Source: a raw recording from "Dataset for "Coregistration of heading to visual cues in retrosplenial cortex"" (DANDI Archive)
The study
The authors image calcium activity in posterior dysgranular retrosplenial cortex, in local excitatory neurons or incoming axons, of awake head-fixed mice in a round, air-floated chamber with visual cues on its wall. Heading relative to the wall changes as a motor or the mouse turns the chamber, or as the mouse itself is turned. They ask how this cortex aligns the sense of heading with visual landmarks.

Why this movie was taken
It is one of many recordings, not chosen for what it shows. Here female mouse SKKS089 is slowly turned by its head plate inside a still chamber (first rotation block, lit according to the protocol). Excitatory neurons express GCaMP6s (Slc17a7-Cre transgenic; brighter when calcium rises). One fluorescence panel, 1.63 µm per pixel, about 780 µm across; 150 frames, 0.4 s apart, 0 to 59.6 s, each averaging 4 raw frames. Heading is steady at 357° through 4.5 s, is 10° by 6 s, then keeps increasing; one full turn is completed at 51.1 s. Frames are digitally turned back and shifted to hold the cells in place, so edges and shading rotate and focus can vary with angle. Smoothing 0.7 px; fixed contrast, gamma 0.85; no bleaching correction.

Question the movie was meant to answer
Does activity of these neurons vary with the mouse's heading as it is turned, and if so, how?

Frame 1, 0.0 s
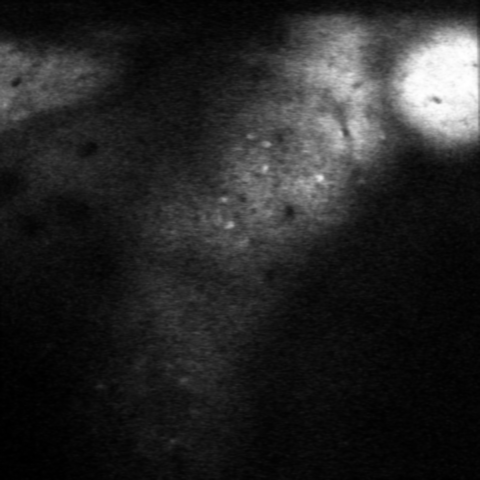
The excitatory neurons of posterior dysgranular retrosplenial cortex, seen here through GCaMP6s, combine visual input with signals about head direction and self-motion arriving from thalamus and other cortex. When one fires a burst, calcium enters through voltage-gated channels and binds the sensor, which brightens within a few hundred milliseconds and fades over a second or more, so each transient lags and smears the spiking. In earlier mouse recordings only a minority of retrosplenial units, about 12%, met a head-direction criterion [PMC10932540], whereas tuning to angular head velocity was widespread and persisted during passive rotation with the head fixed [PMC8823706]. The coming rotation carries the mouse past successive wall cues while also driving its vestibular system, so it can test for heading-dependent activity, but one turn cannot by itself separate heading from turning speed, elapsed time or arousal.

The mouse is now stationary at 357°. A handful of compact spots, probably somata, stand out in the central band of tissue; they may be active or simply rich in sensor, which one frame cannot decide. The diffuse glow around them is probably neuropil, the mesh of dendrites and axons, and the dark slits and spots crossing it are probably blood vessels, which lack GCaMP. The very bright rounded patch at the tissue edge lies close to the display's ceiling, so further calcium rises there would be hard to see; its brightness relative to its surroundings may reflect depth or optical access rather than firing.

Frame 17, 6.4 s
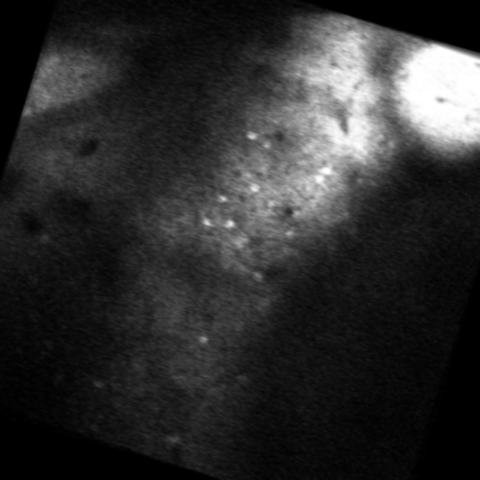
The neurons are already active before the mouse turns, so part of this change cannot be heading-driven. While it sits still at 357°, a soma low in the tissue brightens by 1.2 s and stays bright, others in the central band emerge by about 3 s, and one bright at the start fades. Such asynchronous changes fit ongoing calcium activity, driven perhaps by internal state or the static view. They also confirm that at least some of the compact spots were active cells rather than merely sensor-rich.

A cell touching one of the brightest somata starts to rise from about 3.6 s, before the mouse moves, is distinct by 4.8-5.2 s as the turn begins, and is still bright at 6.4 s, just past 10°. Its early start makes vestibular onset or visual motion an insufficient explanation for the whole response; arousal, the view near 357-10° or ongoing firing remain possible. The neuropil glow also rises, partly before the turn. Other recordings in this dataset likewise brighten in their first second, so the start of imaging may contribute as well as broader input. By 6.4 s, moreover, the vessel outlines have changed shape, so a focal shift may add to the later brightening.

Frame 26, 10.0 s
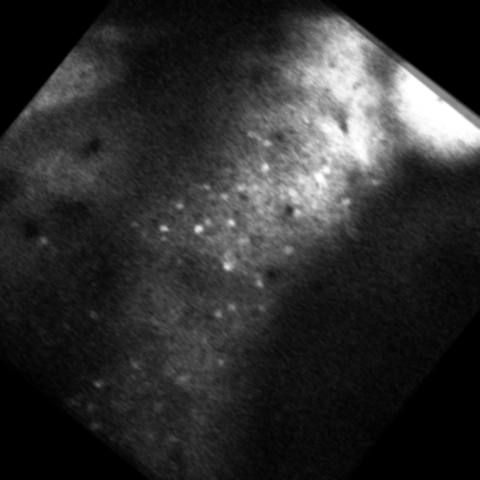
The excitatory neurons take turns being active as the mouse turns toward roughly 35°. The clearest transient is in a soma in the middle of the lower tissue: it rises sharply over 6.8-7.6 s, holds to about 8.0 s and has lost most of its signal by 10.0 s, a time course that fits a burst followed by GCaMP6s decay. The low soma noted earlier dims by 7.2 s as this one rises. In the central band a neighbour of one soma lights up, stays bright through 8.8 s and is faint by 10.0 s, and the adjoining pair that was bright early in the turn dims by 8.8 s. From 8.8 s, cells just below the central band emerge, and by 10.0 s they have been joined by several more across it. This turnover is what neurons with different preferred headings or views could produce, but ongoing firing or arousal could do the same.

The last step needs caution: several cells and the neuropil brighten together between 9.6 and 10.0 s, as does the bright patch. Shared input could cause this, but the frame edge doubles at 10.0 s, so an alignment or focal shift may have brought other cells into view. The patch shrinks only because the turning field cuts it off.

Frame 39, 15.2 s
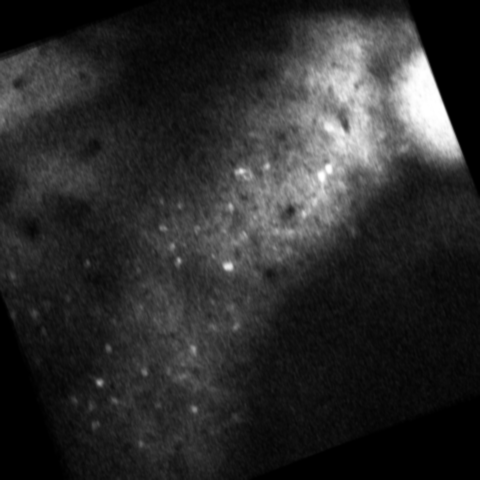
The excitatory neurons keep handing activity on as the mouse turns to roughly 65°, and different groups now differ clearly in timing. Two somata in the central band stay bright through 11.6 s, then fade by 12.8 s. Another, at the band's lower margin, was already bright by 10.0 s, dips near 11.2 s and is strong from 12.8 to 15.2 s. A small cluster higher in the band appears at 12.0-12.4 s and persists, while several cells near a round vessel are bright together by then and mostly fade by 15.2 s. The adjoining pair noted earlier is vivid again by 14.4-15.2 s.

These onsets are staggered over about a second, and the vessel pattern stays about as steady here as anywhere in the movie so far while cells change in opposite directions, which favours real calcium changes over a focal shift. Signals outlasting a second probably reflect repeated spiking plus GCaMP6s's slow decay. Staggered periods fit different preferred headings or views, but the pair's return shows that one cell can be active at well-separated headings, or for reasons unrelated to heading.

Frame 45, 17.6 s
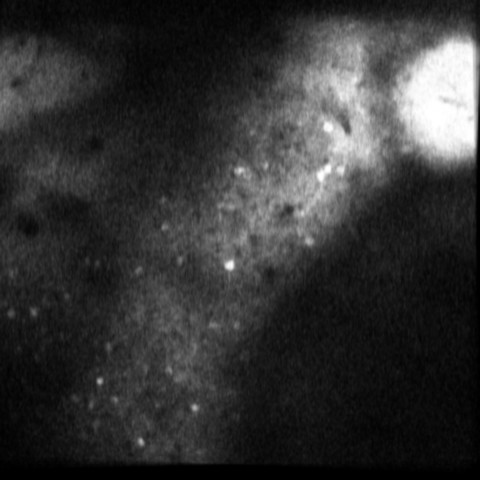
The excitatory neurons continue their staggered activity as the mouse turns to roughly 85-90°, now faster, at about 10° per second, and neighbouring cells differ in timing. A third soma beside the persistently bright pair emerges at 16.0 s, peaks around 16.4-16.8 s and is dimmer by 17.6 s. Another appears at the band's lower margin by 16.4-16.8 s, while a soma next to the slit-like vessel simply holds its signal from 15.6 through 17.6 s. Meanwhile, several cells lower in the tissue fade around 16.4 s. That fits separate spiking histories, perhaps with different preferred headings or views; the quicker turn also changes vestibular drive, and the joint fading could include a small focal shift.

The strong lower-margin soma noted earlier has now stayed bright from 12.8 s, through about 35° of turning. This suggests repeated firing rather than one burst's slow decay: a broad heading preference is possible, but so is a sustained state unrelated to heading. A faint process running from the pair toward the round vessel is probably a neurite. The bright patch regrows only as the turning field uncovers it.

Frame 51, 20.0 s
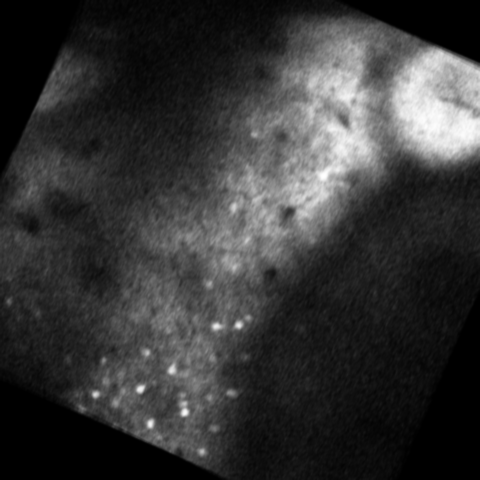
The excitatory neurons keep changing cell by cell until about 19.2 s, as the mouse turns from roughly 90° to 110° at about 10° per second. One soma low in the tissue is strong by 18.0-18.4 s and stays bright. Two cells above it, faint before, brighten over 18.0-19.6 s, while the soma beside the slit-like vessel fades by 18.4 s. A spot along the process below the persistently bright pair is clear at 18.8-19.2 s, perhaps a small soma or active neurite. With vessels steady, these opposite changes are best read as calcium changes.

The step to 20.0 s is different. The strong lower-margin soma loses half its signal within 0.4 s, too fast for GCaMP6s decay from a sustained signal. Many lower cells appear together over 19.6-20.0 s, and the bright patch dims and shows its vessel more fully. A tilt or shift of the focal plane probably explains most of this, so the soma's drop does not mark the end of a heading preference. The diffuse glow of the lower tissue has meanwhile climbed steadily, to well over twice its level at the start, which a gradual tilt or shading turning with the field could also produce.

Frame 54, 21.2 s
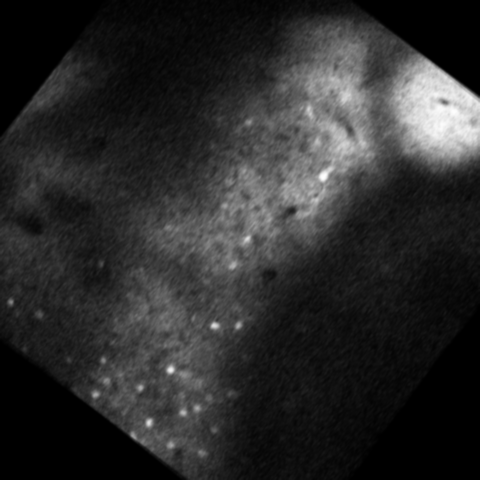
The imaged plane is still moving through the tissue as the mouse turns from roughly 115° to 120°, so only part of this interval reads as neuronal activity. Within 0.8 s the long vessel in the bright patch shortens to a small oval, the slit-like vessel lengthens and the round one flattens. The neuropil glow of the central band fades with them, and a focal shift explains that at least as well as falling input.

One soma of the persistently bright group sharpens over 20.4-20.8 s and stays bright, with a short process on one side and a thin one running toward the round vessel. These are probably its dendrites entering focus, which supports the earlier neurite reading. Two somata in the lower band appear together at 20.4 s. One lies where the strong lower-margin soma dropped at 20.0 s, so that cell has partly come back: the drop was a focal slip and its firing had not ended. It is weaker than before, so some decline in calcium may still be under way.

Lower in the tissue, two somata dim by 20.8 s while a nearby one stays strong and another emerges at 20.4 s. These opposite changes suggest some separate calcium histories, but vessel movement leaves any heading preference here unproven.

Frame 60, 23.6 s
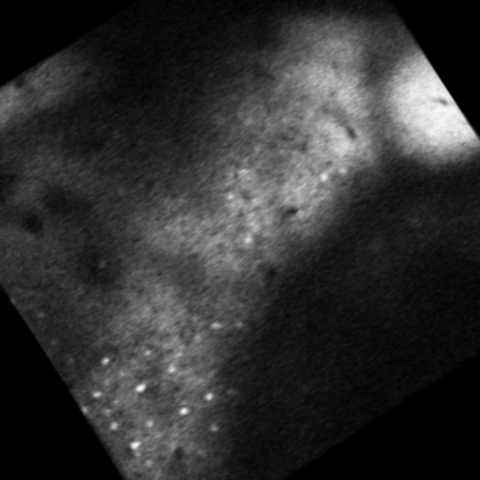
The lower neurons pass activity between close neighbours as the mouse turns from roughly 125° to 145°. One soma fades from 22.8 s and another dims by 23.6 s, while one between them strengthens and one at the cluster's inner margin, barely visible at 21.2 s, is clear from 22.4 s and stays bright. Such opposite changes so close together are hard to explain by focus alone, so distinct calcium histories are likely. The strong soma at the cluster's lower edge was only uncovered by the turning field, so its onset is unknown. The diffuse glow around the whole cluster keeps rising as well; because it climbs smoothly with the turn, slow tilt or rotating shading is a likelier cause than growing input.

In the central band, the persistently bright soma holds to 23.2 s and is about a fifth weaker at 23.6 s, so it is still calcium-loaded and probably still spiking. Its neurites fade earlier, by about 22.4 s, while a small spot emerges beside it, so a slight focal drift probably contributes; the vessel in the bright patch also regains a thin tail. Two somata between the band and the lower cluster dim together, which either cause could produce. Turnover persists, but heading preference remains unproven.

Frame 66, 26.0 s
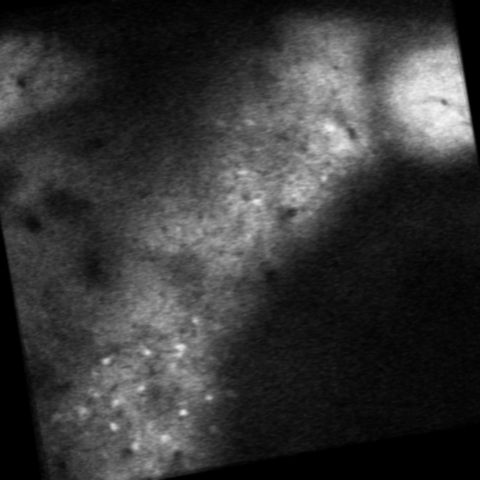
The lower neurons are losing contrast as a group while a few new ones appear, as the mouse turns from roughly 145° to 165°. The strong soma in the middle of the lower cluster fades over about 24.4-26.0 s, the one at its lower edge weakens after 25.2 s, and most of their neighbours soften too, although the diffuse glow around them is still rising. Each loss is slow enough for GCaMP6s decay, but one happening across nearly the whole cluster points as much to drifting focus as to many cells stopping together. Against that trend, a soma at the cluster's upper tip emerges by 24.4 s, and a close group just below it is bright by 26.0 s. These go the opposite way and so are more likely to be newly recruited neurons, perhaps by a new heading or view.

The persistently bright central-band soma holds near its 24.0 s level through 24.4 s and then declines gradually to 26.0 s, which fits falling firing. Tissue beside the slit-like vessel brightens by 26.0 s, but the thin vessel in the bright patch lengthens as the patch dims, so focal drift may contribute to these changes. Heading preference still needs repeated turns.

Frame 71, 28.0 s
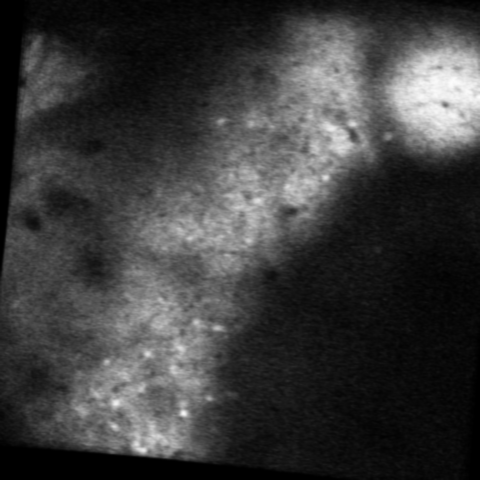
The excitatory neurons continue their turnover as the mouse passes from roughly 165° to 180°, now with clearer recruitment in the central band. A soma at the band's lower margin strengthens by 26.8 s and stays bright, while another on the opposite side emerges at 26.4-26.8 s and weakens from 27.6 s. A round spot, probably a soma, appears in the dark gap beside the bright patch over 26.4-26.8 s and persists. Signals lasting more than a second fit repeated spiking and slow GCaMP6s decay.

In the lower cluster, one soma near the bottom fades by 27.2 s while another nearby remains visible throughout, and the close group recruited earlier dims by 28.0 s. Most cells there have now softened together, to well under half their contrast of four seconds ago, while the diffuse glow is at its highest so far. Silenced neurons surrounded by more active neuropil is possible, but a plane tilting away from the somata is simpler.

The final step is also uncertain: somata appear together beside the slit-like vessel, in the upper band and next to the cluster's tip. The patch's vessel has meanwhile shrunk to a dot, so a focal shift may have revealed some of them; new heading preferences cannot be inferred.

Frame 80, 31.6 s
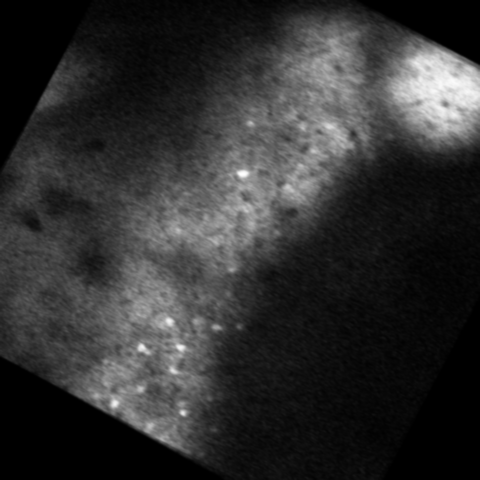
The excitatory neurons now settle into a steadier active set as the mouse turns from roughly 180° to 205°. A soma in the middle of the central band and one at the top of the lower cluster, both absent at 28.0 s, are bright by 28.4-28.8 s, and both hold that signal to 31.6 s. Lasting about three seconds, over 20° of turning, these signals probably reflect continued spiking as well as slow GCaMP6s decay. The central one lies where the small cluster was bright from about 12.4 to 19 s, so the same neuron, or a close neighbour at another depth, may be firing again at a very different heading. Their shared onset is less secure, because several lower cells regain sharpness at the same step; focus could have uncovered cells that were already active.

Later changes are more local. Beside one lower soma, a close neighbour emerges by 29.6-30.4 s and remains, while a cell nearby becomes compact and brighter and another just below it softens. The main vessel dot in the bright patch persists meanwhile, favouring separate calcium histories. The round spot beside that patch fades after 28.8 s. Neuropil glow falls by 31.6 s, from weaker input or altered optics. Broad heading preference or sustained arousal remain equally possible.

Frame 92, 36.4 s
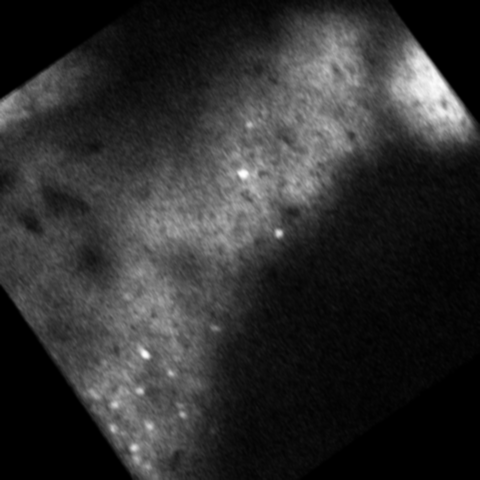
The excitatory neurons now show brief, clearly resolved calcium transients as the mouse turns from roughly 205° to 230°. Two somata in the upper band, one facing the bright patch and one at its lower margin, emerge by 33.2 s and peak near 34.0 s. The margin cell is nearly gone by 35.6 s, the other faint. Fading over 1-2 s fits GCaMP6s decay after a burst, and nearby vessels hold fairly steady, so focus is a weaker explanation. The margin cell sits within about 10 µm of the soma of the early bright pair, so one neuron may be firing here at several headings. A third soma at the band's dark edge rises with them and dips slightly at 34.8 s, but recovers and stays bright, suggesting renewed firing. Their shared onset could reflect common input or arousal as readily as heading.

In the lower cluster, the top soma drops sharply at 32.0 s and is faint by 33.2 s. One member of a close pair also fades, and its neighbour is strong from 34.0 s, so adjacent cells keep separate histories. The central-band soma has stayed bright since 28.4-28.8 s, across about 45° of turning, consistent with broad preference or sustained state.

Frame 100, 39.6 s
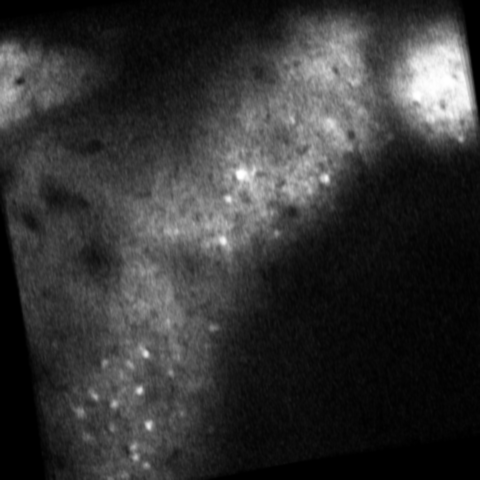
The excitatory neurons hand activity along the central band's dark edge as the mouse turns from roughly 230° to 255°. The soma bright there at 36.8 s declines from 37.6 s and is down to about half by 39.2 s, slow enough for GCaMP6s decay as firing drops. Nearer the bright patch, the margin cell that fired briefly around 34 s is faint at 37.6 s, strong by 38.4 s and still bright at 39.6 s, so it probably keeps spiking this time. A third emerges at the lower margin by 39.2 s. A thin dark cleft and a second vessel dot appear by about 38.0 s, so a small focal shift may contribute early on, but vessels then change little while the third cell appears.

In the lower cluster, one soma stays strong until 38.4 s and then loses more than half its signal by 39.2 s, while two nearby strengthen by 38.0-38.4 s. The central-band soma has now stayed bright through about 70° of turning, which makes a narrow heading preference less likely, though not a broad one or sustained arousal.

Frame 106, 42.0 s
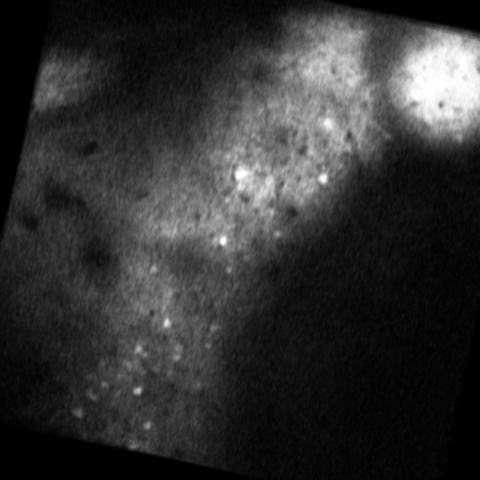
The excitatory neurons continue to exchange activity as the mouse turns from roughly 260° to 280°. In the upper band, a soma that was only a diffuse glow at 39.6 s is distinct by 40.0 s and stays bright, so it probably keeps spiking. At the top of the lower cluster, a strong soma fades over 40.0-40.8 s, at a rate GCaMP6s decay allows. Higher up, the soma that had been bright from 28.8 to 31.6 s is visible again by 40.0 s and brightens through 42.0 s, so that site is active at two headings about 70° apart. Loss and gain at different times fit separate firing histories, and the return argues against a single narrow preferred heading for that cell.

The last step is less secure: a small soma below the persistently bright central one disappears, while tissue beside it brightens and dark gaps there sharpen. A focal shift could contribute, although the main vessel dot in the bright patch persists. The lowest cells are partly lost only to the turning field edge.

The central soma has now been bright across about 90° of turning, and the lower-margin soma also holds. Such persistence makes the central one a poor candidate for narrow heading tuning.

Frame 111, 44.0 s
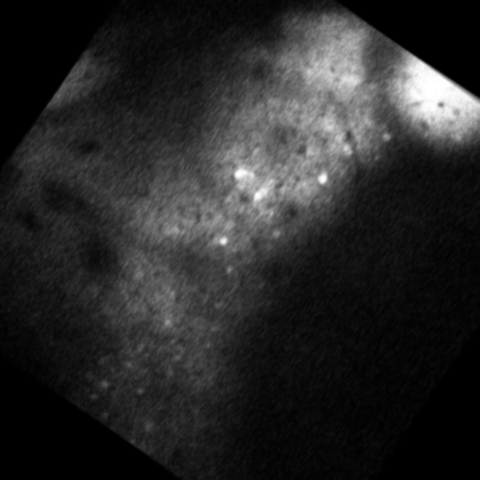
The excitatory neurons shift activity within the central band as the mouse turns from roughly 280° to 300°. The upper-band soma active since 40.0 s dims slightly at first and loses about half its signal by 44.0 s, at a rate GCaMP6s decay allows after firing drops. A soma beside the dark cleft emerges by 42.4-42.8 s and remains visible, and a small spot in the gap facing the bright patch sharpens by 43.6-44.0 s, where a spot was also seen around 27-28.8 s. Next to the persistently bright central soma, a diffuse streak becomes a compact bright soma by 44.0 s, probably a neighbour starting to fire.

Most of the lower cluster dims together from 42.8 s, and its top soma follows by 44.0 s. Shared loss of input is possible, but the diffuse glow of that tissue has been falling smoothly ever since about 180°, mirroring its earlier rise, and a second vessel dot appears in the patch. Tilt or shading that turns with the field therefore probably explains much of the dimming.

The central soma has now stayed bright across about 110°, and the lower-margin soma also holds, which still argues against narrow tuning of the central one.

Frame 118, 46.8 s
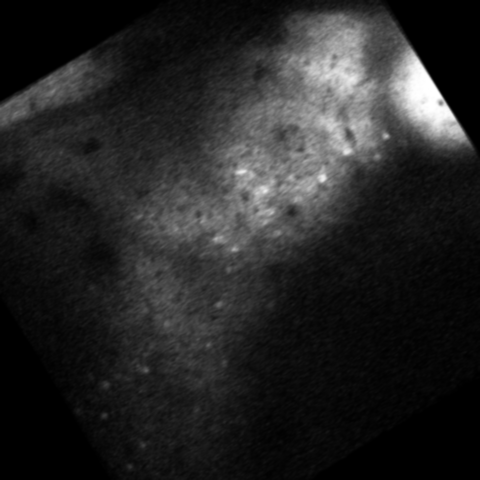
The cells that had stayed bright longest now part ways as the mouse turns from roughly 300° to 325°. The lower-margin soma weakens from 44.8 s and has lost more than half its signal by 46.4 s, a decline GCaMP6s decay allows, while a close neighbour is visible by 46.0 s. The bright central site keeps most of its peak signal but shrinks from a round soma to a thin streak over 44.8-45.6 s, so here the change is more in the plane that cuts it than in calcium; whether the same cell is still in view is uncertain. The small streak in the bright patch disappears at about the same time, which also points to focus.

In the lower cluster most remaining somata lose contrast together by 44.8 s, in step with the falling glow there, so the loss need not mean they stopped firing.

At the band's dark edge, a soma stays bright, dimming only slightly. The one beside the cleft dips at 45.2-45.6 s but is strong again by 46.4 s, as another emerges nearby and a third appears above the lower cluster. Renewed firing is plausible, although the cleft's darker, fuller outline by 46.8 s leaves focus as an alternative.

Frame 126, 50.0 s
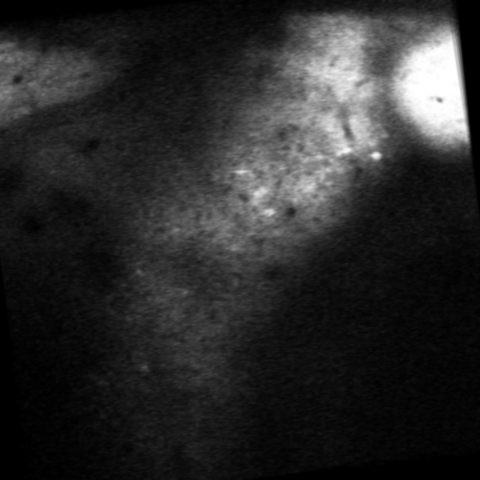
The excitatory neurons hand activity between close neighbours at the central band's dark edge as the mouse turns from roughly 330° to 350°. The soma nearest the saturated patch fades after 47.2 s and is almost gone by 49.6 s. The one just below it, faint until 48.4 s, brightens by 48.8 s and is strong at 49.6–50.0 s. Another soma farther along the edge also fades over 48.0–49.6 s, slowly enough for GCaMP6s decay, while one beside the round vessel emerges by 48.4 s and stays bright. Such opposite timing suggests separate firing histories.

The somata at the band's lower margin and most of the lower cluster fade together. Reduced shared input could do this, but the slit-like vessel lengthens and the patch's vessel regains a thin tail, so a focal shift probably contributes.

The heading is now nearly back at its start, so the coming frames can begin to test whether the same cells return at the same headings.

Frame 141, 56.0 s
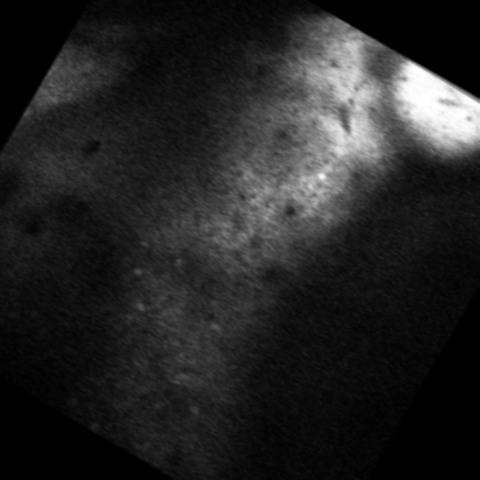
The mouse passes its starting heading at 51.1 s and reaches roughly 25°, and the soma of the early bright pair becomes active again. A soma between the round and slit-like vessels, faint at 50.0 s, is visible by 51.2 s, strong by 52.8 s and still bright at 56.0 s, and it lies where the brightest soma lay at 0-6.4 s. Its adjoining partner is also visible around 52.0-52.8 s, though weaker than before. So the pair does return near its first heading, as heading tuning predicts. The same site has also been bright at several other headings, near 60-160° and 240-340°, so narrow tuning to the starting heading is unlikely.

Other cells change differently. The soma at the central band's dark edge dims from 52.0 s and is faint by 53.6 s, and the spots beside the round vessel fade over the same period, slowly enough for GCaMP6s decay. Two low somata, both bright early in the first pass, brighten again by 52.0-52.8 s and then weaken. Small spots at the lower cluster's top emerge from about 54 s.

The vessels now resemble their first-pass outlines, yet several other cells active near 0-25° the first time stay dark, which is hard to blame on focus alone. Later the patch's vessel stretches into a pale streak, so focus may still contribute.

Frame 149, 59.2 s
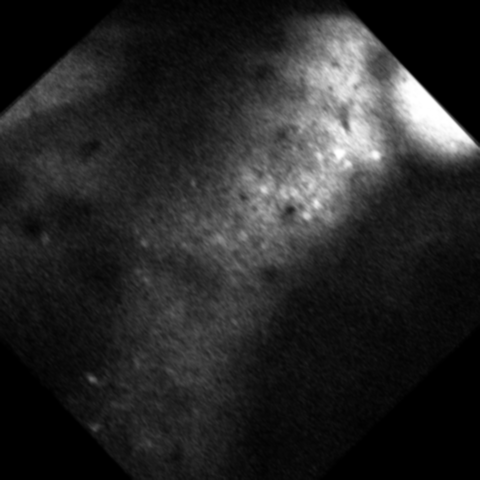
The excitatory neurons of the central band become active again as the mouse turns from roughly 27° to 42°. The soma between the round and slit-like vessels is still bright at 56.4 s, then fades by 57.2-57.6 s. Meanwhile a soma just below the slit-like vessel is bright from 56.8 s. The one at the band's dark edge near the bright patch, which had faded at about 53 s, climbs gradually over 56.8-58.4 s and stays bright to 59.2 s. A rise spread over more than a second, with nearby vessels holding, suggests renewed, sustained spiking. The patch's own vessels are lost only because the turning field edge cuts them off.

Later changes look equally local: a soma beside the round vessel strengthens by 57.2-57.6 s and a close neighbour by 59.2 s. Two low somata also become clear as the lower cluster's spots fade.

Many band cells emerged near 40° on the first pass too, but mostly not these. The vessels line up closely with that pass, so cells can be compared: the several strongest then stay dark now, and the dark-edge soma, silent then, is bright. Only the two beside the round vessel lie near cells that lit up at 12-15 s, around 45-65°. So the return is of activity in the band more than of the same cells, which weakens strict heading locking.

